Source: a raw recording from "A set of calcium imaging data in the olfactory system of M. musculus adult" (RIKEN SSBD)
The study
The collection uses in vivo two-photon GCaMP imaging of the adult mouse olfactory system to compare activity during nasal airflow (natural breathing, artificial sniffing or continuous flow) and during odors at several dilutions.

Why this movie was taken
It is one trial of many in a series on mechanosensory (airflow) responses and was not chosen for what it shows. It films olfactory sensory neuron cell bodies in the olfactory epithelium; GCaMP (variant not recorded) brightens when calcium rises. Site and odor (identity unknown) are inferred from a folder name. Artificial sniffing is inferred at one cycle per 0.6 s. Stimulus times are not recorded; odor onset near 49 s is an estimate from signals in sampled trials, so it is not independent timing evidence. Both panels show the same 509 x 24 µm strip, 0.66 µm per pixel. Top: fluorescence, lightly smoothed. Bottom: dF/F against the 42-47 s mean, 3 µm blur, offset not subtracted (black no change; red +18%, yellow +48%, white +90% or more; blue -15%, cyan -30%). 282 frames, 0.106 s apart, each the mean of 3 scans, cover 30.0-59.8 s of a 60 s recording. There is no motion or bleaching correction; airflow may move tissue.

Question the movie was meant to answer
Does calcium in these cell bodies change during artificial sniffing or around the presumed odor period, and if so, in which cells and when?

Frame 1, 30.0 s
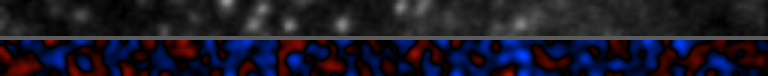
Olfactory sensory neurons are bipolar cells whose somata pack the olfactory epithelium. Each sends a dendrite to the mucosal surface, where its cilia meet the air, and an axon to the olfactory bulb, and typically expresses one odorant receptor. From other work, receptor binding raises cAMP through Golf and adenylyl cyclase III; CNG channels then admit calcium, calcium-gated chloride efflux adds to the depolarization, and spiking opens voltage-gated calcium channels in the soma, which is probably most of what somatic GCaMP reports. Some of these neurons also respond to airflow pressure, apparently through the same cAMP cascade, so each sniff could drive them without odor. The trial asks whether these cells follow 0.6 s sniffs or respond near the presumed odor onset at about 49 s.

At present the neurons show no clear coordinated calcium response. Scattered somata several micrometres across stand out from a dim neighbourhood, which could reflect higher resting calcium, more GCaMP or better focus. Relative to the later 42–47 s reference, small rises and falls are intermixed along the strip and do not consistently follow the bright somata, as expected mostly from noise, with slight tissue movement possible. One frame cannot reveal sniff-locked activity.

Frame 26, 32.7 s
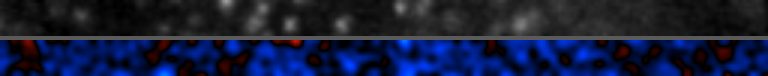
The sensory neurons still show no clear calcium response, and none of the bright somata switches on or off over these 2.7 s. The same cells hold their places and roughly their brightness, so their prominence looks like a lasting difference in indicator, resting calcium or focus rather than brief firing.

The one change is a shallow dimming shared by nearly all cells that comes and goes. The strip dips near 30.5, 31.6, 32.2 and 32.7 s, each time for 0.1-0.3 s; the last is deepest, with dim tissue about 4% and most bright somata about 10% below the 42-47 s reference. Such brief falls in somata and the tissue between them together would be odd for calcium leaving many neurons at once. A small shift of the epithelium through focus, perhaps with airflow, probably explains them better, because compact cells lose more light than diffuse tissue. The dips are about 0.4-1 s apart, so a link to the 0.6 s sniff is possible but not yet established.

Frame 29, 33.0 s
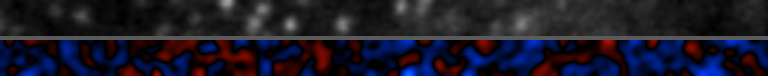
The sensory neurons as a group lose the shallow dip of the last note: over about 0.3 s the strip goes from mostly below its 42-47 s reference to a mixture of small rises and falls, with most of the recovery in the last 0.2 s. This is a return toward baseline, not a response. Several bright somata, including the lower cell of the close pair and the two compact cells beside it, regain about 10% while dim tissue regains about 2-3%, but no cell climbs clearly beyond its earlier level.

So quick a reversal argues against bleaching or slow focus drift as the cause of the dip. A small tissue shift with airflow still fits best: refocusing restores compact cells more than diffuse tissue, and many cells recover together. Calcium entry into many airflow-sensitive somata could also brighten cells more than tissue, so that difference alone does not decide. The recovery would fit within half of a 0.6 s sniff cycle, but one dip and recovery cannot show a rhythm.

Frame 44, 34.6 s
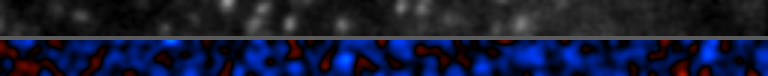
The sensory neurons again share shallow, brief dimmings, now at a fairly regular pace. The strip falls below its reference around 33.5 s, 34.1 s and 34.6 s, with more evenly mixed signal between. That spacing matches the inferred 0.6 s sniff, and over the first 4.6 s the tissue also slides sideways by about 0.1 µm either way at the same pace. The phase of the airflow is not recorded, so which part of the sniff dims the cells stays unknown.

Airflow rocking the epithelium slightly in and out of focus is the likelier cause: dim tissue falls along with the somata, the cells themselves shift, and several bright cells look softer or dimmer at 33.5 and 34.6 s, then sharp at 34.2 s. Sideways motion this small could hardly dim a soma by 10%, so most of the effect would have to come from movement in depth. A weak calcium rhythm shared by many airflow-sensitive neurons could be hidden beneath it. No soma shows a sustained rise of its own, so there is still no clear evidence of selective firing.

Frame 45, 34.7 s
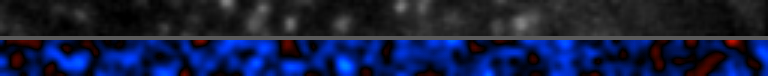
The sensory neurons sink further into the shared dip, which deepens over this 0.1 s to the lowest point so far: nearly all of the strip now lies below its 42-47 s reference. Because the dimming carries over into a second frame, it is less likely to be a single-frame brightness glitch.

The fall is greatest in the bright somata. Both cells of the close pair and the two compact cells beside it sit about 15-20% below reference, against about 5% for the dim tissue between them. The prominent soma further along does the opposite, regaining most of what it had lost. Slight defocus or displacement of the epithelium, probably by airflow, would produce this mix, since it costs compact cells more light than diffuse tissue and can bring another cell into focus. GCaMP signals in cell bodies usually decay over several tenths of a second or longer, so a drop this quick fits less well with calcium being cleared. No neuron shows a clear calcium rise of its own.

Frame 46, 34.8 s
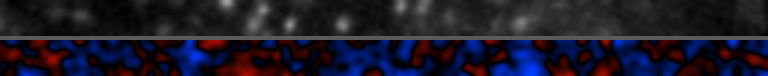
The sensory neurons come out of the shared dip within a single 0.1 s step: the strip goes from mostly below its 42-47 s reference to a patchwork of small rises and falls. The deep part of the dip, already present at 34.6 s, lasted roughly 0.2 s, short enough to fit inside one inferred sniff cycle.

The close pair and the two compact somata beside it regain 12-17% and look distinct again, while the prominent soma further along dims to about 9% below reference and the tissue around it falls too. Sharpening in some cells with fading in another suggests the epithelium shifted back, bringing different cells into the focal plane. GCaMP can brighten this fast when calcium enters, so speed alone does not rule out firing, but the cells only return to about their reference and dim tissue recovers with them. No neuron shows a clear calcium response of its own.

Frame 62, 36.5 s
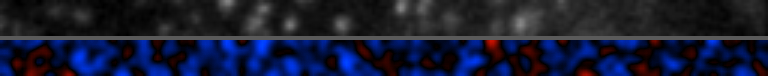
The sensory neurons still show shared fluctuations, and one prominent soma changes more lastingly. That soma, which faded at 34.8 s, has averaged about 7% below its 42-47 s reference so far; between 34.9 and 35.2 s it climbs to the reference and stays there. A soma at one strip edge brightens by about 5% at the same time, while another on the opposite side of the close pair dims by about 4%. Rises in some cells and a fall in another, all near 35 s, suggest the tissue settled into a slightly different focal position rather than that one cell began firing, though a small calcium step in the prominent soma cannot be excluded.

The shared dips continue near 35.5 s and 36.5 s, with an even mixture between. In both, compact somata soften along with dim tissue while the prominent soma holds near reference. These dips are farther apart than 0.6 s, so sniff-paced movement alone does not set their depth; a second, slower movement near 1 s, perhaps the animal's own breathing, may add to it. No neuron shows a rise above its reference that suggests selective firing.

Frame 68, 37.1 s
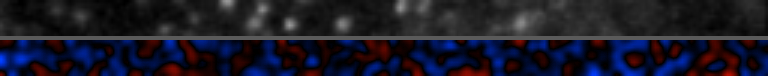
The sensory neurons go through one full shared fluctuation here, sampled closely enough to follow. The strip is mostly below its 42-47 s reference at 36.5 s, climbs to an even mixture by 36.7 s, and rises slightly above reference at 36.8 s, mainly in the half with most of the bright somata. It is mostly low again at 37.0 s and mixed at 37.1 s. The lows are about 0.5 s apart, so a rhythm near the 0.6 s sniff cycle stays possible, but one cycle cannot establish it.

The rise and fall are about equally quick, whereas somatic GCaMP usually brightens faster than it decays. The small peak also spans dim tissue between cells. At 37.0 s one bright soma softens while the prominent soma further along looks sharp, with tissue beside it above reference. Slight epithelial movement plus noise still explains this best; no neuron shows its own sustained calcium rise.

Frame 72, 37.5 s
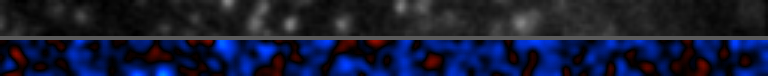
The sensory neurons pass through a second shared fluctuation like the one just before. From the 37.0 s low, the strip reaches an even mixture, slightly above its 42-47 s reference in places, at 37.2-37.3 s. It then falls mostly below within one 0.1 s step and lower still at 37.5 s. Successive lows about 0.5 s apart strengthen the case for a repeating process near the 0.6 s sniff cycle. The latest low may not have bottomed out, so the period is still loose, and locking cannot be tested without an airflow record.

The cells do not change together. At 37.3 s several compact somata are sharp while the prominent soma further along is slightly softer; at 37.4 s that cell firms up as the others fade. Dim tissue falls too. This opposed pattern fits airflow tilting or shifting the epithelium through focus, though a small shared calcium component could be hidden beneath it. No neuron shows a sustained calcium rise.

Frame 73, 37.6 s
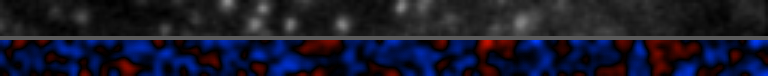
The sensory neurons begin to come out of the shared low, but only partly. Much of the strip is still below its 42-47 s reference, though less deeply than 0.1 s ago, and the patches above reference have grown. This suggests the low bottomed out near 37.5 s, about 0.5 s after the one at 37.0 s, roughly compatible with 0.6 s sniffs.

The neurons again change unevenly. The close pair, which had blurred together, separates into two somata and regains 7-9%, and one compact cell beside it regains about 10%; the other compact cell falls to about 11% below reference, and the prominent soma further along hardly changes in brightness. The largest patches above reference lie mainly in dim tissue rather than over the bright cells. Neighbours that swap brightness within 0.1 s, without any passing its reference clearly, fit slight movement of the epithelium through focus, plus noise, better than calcium entry into particular cells. No neuron shows a clear response of its own.

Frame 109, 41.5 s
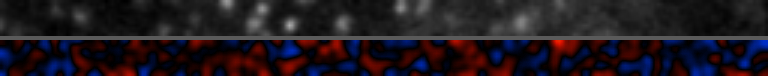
The sensory neurons keep fluctuating together, with further lows near 38.3, 38.6, 39.5 and 40.6 s, and at 39.5 s comes the clearest single view of the epithelium moving. The close pair smears into one slanted streak, the prominent soma further along elongates, and most bright cells fall 11-16% below the 42-47 s reference. Loss of calcium would dim a cell but not stretch it, so probably the tissue was displaced while the scans were being averaged. Within 0.1 s the dip has largely reversed.

Taken with the earlier cycles, the fluctuation now has a clear period of 0.60 s, matching the inferred sniff, and the tissue slides sideways by about 0.1 µm either way at that same period. A second rhythm near 1.0 s adds to it, without an obvious sideways slide. Its pace lies within the 0.5-1.5 Hz breathing of anesthetized mice in other work (PMC7335155), so it may be the animal's own breathing. When lows of the two coincide the dip deepens, so dips of unequal depth do not argue against sniff locking. A slow 1-2% upward drift follows no particular soma, and no neuron shows a sustained calcium rise.

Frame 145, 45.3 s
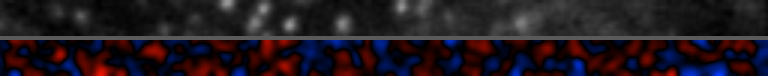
The sensory neurons stay in their baseline state, with shared dips near 42.7 s, 43.7 s and 44.6 s and nothing sustained. Because this stretch lies mostly inside the 42-47 s reference window, values scattered around zero are partly built in.

The dips again sort the cells by place rather than by activity. At 44.6 s the close pair and the two compact somata beside it soften and fall about 7-15% below reference, while the prominent soma further along stays slightly above and reaches about 11% above 0.1 s later. At 42.7 s the same cells fade by 6-10% as that soma brightens. By 45.3 s the somata are compact again. The recurring opposition supports tissue tilting through focus over cells switching off calcium entry.

The 0.6 s fluctuation and the sideways slide at the same period persist, and so does the slower rhythm near 1.0 s. Their overlap probably explains why dips vary in depth and do not appear on every sniff. Both rhythms can therefore be movement, one likely driven by the artificial airflow, the other perhaps by the animal's own breathing.

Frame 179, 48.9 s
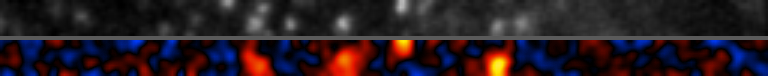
Four sensory neurons have now raised their calcium, the first selective response in this trial. The previously faint cell, beside a brighter neighbour, leads: it starts at about 48.4 s and reaches about 50% by 48.9 s. The lower cell of the close pair, a soma at the strip's edge and one of the two compact cells follow between about 48.6 and 48.9 s and stand near 25-35%. Until the lead cell rose, the strip only flickered around its reference.

The other cell of the pair, the second compact soma and the faint cell's bright neighbour show no comparable rise, and the dim tissue stays mixed. Tissue movement would hardly pick out separate cells this way. In three other trials of the same field these four cells rise between about 48.4 and 49.0 s, the faint cell first each time, so they probably answer a repeated stimulus rather than fire spontaneously. Odor is the likely trigger: neurons whose receptors bind it would fire and admit calcium through voltage-gated channels. The timing estimate itself came from such signals, however, and an airflow change remains possible. Resting brightness evidently did not predict responsiveness.

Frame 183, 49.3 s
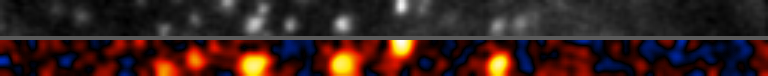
The neurons' response is building and recruiting: the four active somata keep gaining calcium, and two dim cells on the far side of the close pair join them. Those two are near baseline at 48.9 s, begin rising at 49.0 s and reach roughly 30-40% by 49.2-49.3 s. The edge soma climbs furthest, toward 90%, and the lower cell of the pair and the responsive compact cell roughly double their rise to about 50-60%. The previously faint cell was already near 50% and gains least.

Steady growth across 0.4 s, confined to compact somata, strengthens the case for firing over tissue movement. The other compact cell, the pair's upper member and the faint cell's bright neighbour still show no clear rise. Such staggering would be expected if an odor reached cells with differently sensitive receptors, or reached their cilia through the mucus at different times. Continued spiking probably admits calcium faster than the somata clear it, but an airflow trigger is not excluded.

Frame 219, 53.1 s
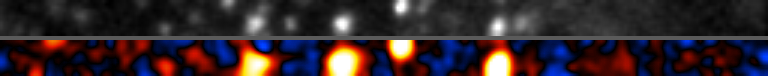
The responding neurons now diverge: strong responders hold high calcium while the two weaker ones rise and then fall. The edge soma and the responsive compact cell reach the 90% ceiling of the scale near 50 s and the lower cell of the pair by about 50.6 s; their raw fluorescence then stays nearly level to 53.1 s. The previously faint cell, first to respond, is still brightening and now outshines its neighbour. The two weaker cells peak at about 60% and 50% near 50.6 s and fall to about 30% by 53 s, a little lower in a shared dip at 53.1 s.

A small patch at the strip's edge beyond them rises from about 49.4 s and holds near 30% by 51.5 s, perhaps a seventh, partly cropped cell. Another faint patch nearby reaches about 20% near 50.5 s and is back near 10% by 53 s, perhaps a brief eighth. Non-responding neighbours remain near baseline.

Different receptor sensitivities probably set how long each cell fires; the early decline could reflect adaptation, in which calcium-calmodulin desensitizes CNG channels and restrains cAMP (PMC7676898), or falling odor. Diverse response shapes across neighbouring cells, stable for each cell, are known from other work (PMC7335155).

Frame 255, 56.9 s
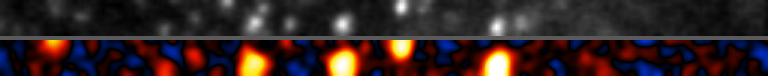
The responding neurons settle into a sustained phase: about 8 s after onset, the four strong responders still hold high calcium and sag only slowly. The lower cell of the close pair, the compact cell and the edge soma slip from mostly saturated at 53.1 s to roughly 70-90% by 56.9 s. The previously faint cell stays at the 90% ceiling of the scale; its raw fluorescence crests near 54 s and then begins a slight decline of its own. GCaMP usually fades faster than this once entry stops, so continued firing, with partial adaptation or waning odor, probably maintains the signal, though slow calcium clearance could contribute.

The two weaker cells keep falling, only more slowly, from about 30% near 53 s to about 15-20% by 57 s, so they have not clearly reached a plateau. Meanwhile the cropped seventh cell holds at about 25-33%; its brief excursions higher are flicker. Such different courses fit cell-specific sensitivity and adaptation better than odor level alone. The non-responding neighbours remain near baseline, apart from a shallow shared dip near 55.0 s, probably movement.

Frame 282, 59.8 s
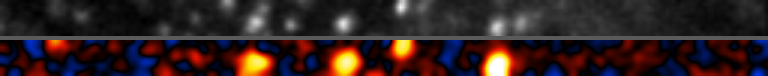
The responding neurons stay in their sustained phase to the end of the recording, with calcium slowly draining from all four strong responders. The lower cell of the close pair, the compact cell and the edge soma ease from roughly 70-90% to about 60-70% by 59.8 s, with flicker on the way. The previously faint cell still sits at the 90% ceiling, but its raw fluorescence shows that it too has lost about a fifth of its rise since 54 s. The weaker cells continue down to about 10-15%, and the cropped cell holds near 25%. This unequal sag in nearby cells probably reflects different odor sensitivity, adaptation or calcium clearance; falling odor could contribute. No sharp shared fall marks the end of the stimulus.

The non-responders remain near baseline and keep flickering at the 0.6 s sniff period, as before the response. The weaker responders flicker in nearly the same phase, with larger swings now than at baseline. Movement would swing a brighter cell more, so this adds no clear evidence of sniff-locked firing, though a small locked calcium signal could be hidden. Overall, the trial shows a selective, lasting response near the presumed odor onset, but no convincing somatic response to sniffing alone.

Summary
Olfactory sensory neurons detect odorants with cilia in the nasal mucus. Known transduction runs through cAMP and CNG channels to spiking, and calcium entering the soma then brightens GCaMP. From 30 to about 48.4 s, no neuron showed a sustained rise that suggested selective firing. The strip instead fluctuated with a 0.60 s period, matching the inferred sniff, by about 1% either way in dim tissue and 3% in many bright somata, with a second rhythm near 1.0 s. The tissue also slid about 0.1 µm either way at the sniff period, and once somata appeared to stretch (39.5 s), so the epithelium was probably moving through focus.

Four somata then gained calcium while close neighbours stayed near baseline: a faint cell from about 48.4 s and three others by 48.9 s. Two weaker cells joined from 49.0 s, and a cropped cell at the strip's edge from about 49.4 s. The strong responders passed 90% by about 50.6 s. Three sagged to about 60-70% by 59.8 s; the fourth, faint at rest, stayed at the 90% display ceiling, though its raw fluorescence fell slowly after 54 s. The weak cells peaked at about 50-60% near 50.6 s and declined to about 10-15%. Continued firing with partial adaptation probably explains these courses, though slow clearance could contribute.

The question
The movie answers it partly. Around the presumed odor period the answer is clearly yes: four strongly and two weakly responding somata, plus a probable cropped seventh and perhaps a brief eighth, rose between about 48.4 and 50.5 s, and the strong ones stayed high to 59.8 s. The 48.9 and 59.8 s frames show this against the baseline at 30.0 s. The same main cells rise at the same time in three other trials of this field, so the response follows a repeated stimulus. Odor is the likely cause, but the estimated onset is no independent check and an airflow change is not excluded.

For sniffing, there is a fluorescence rhythm at the sniff period but no convincing somatic calcium response. Its deepest dips (34.7, 37.5 s) include dim tissue, one soma tends to brighten as others fade, the tissue slides at the same period, and the slower rhythm affects many of the same places. Movement therefore probably dominates. A small sniff-locked calcium signal could be hidden, and no airflow record exists to test its phase.

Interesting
1. Resting brightness did not predict responsiveness: a faint cell responded first and became one of the strongest responders while its brighter neighbour stayed flat. It led in all four trials. Receptor identity may matter more than resting calcium or GCaMP level. The contrast is clear, the cause uncertain. Test with an odor panel, forskolin to check that silent cells can respond, and a calcium-insensitive co-label.

2. Responders to apparently the same stimulus followed different courses: weak cells joined later and fell early, while strong ones persisted. Receptor affinity, adaptation or odor access could differ. Each cell kept a similar course in the other trials, as in earlier work (PMC7335155), so I am confident of the difference, less so of the cause. Test with repeated dilutions, measured odor timing and receptor identification.

3. The tissue carries two rhythms, 0.60 s and about 1.0 s. The first keeps nearly the same phase in all four trials, as an external sniffing device would; the second may be the animal's own breathing. Movement is likely, its drivers inferred. Test with pressure and breathing records, a calcium-insensitive label and a no-flow control.

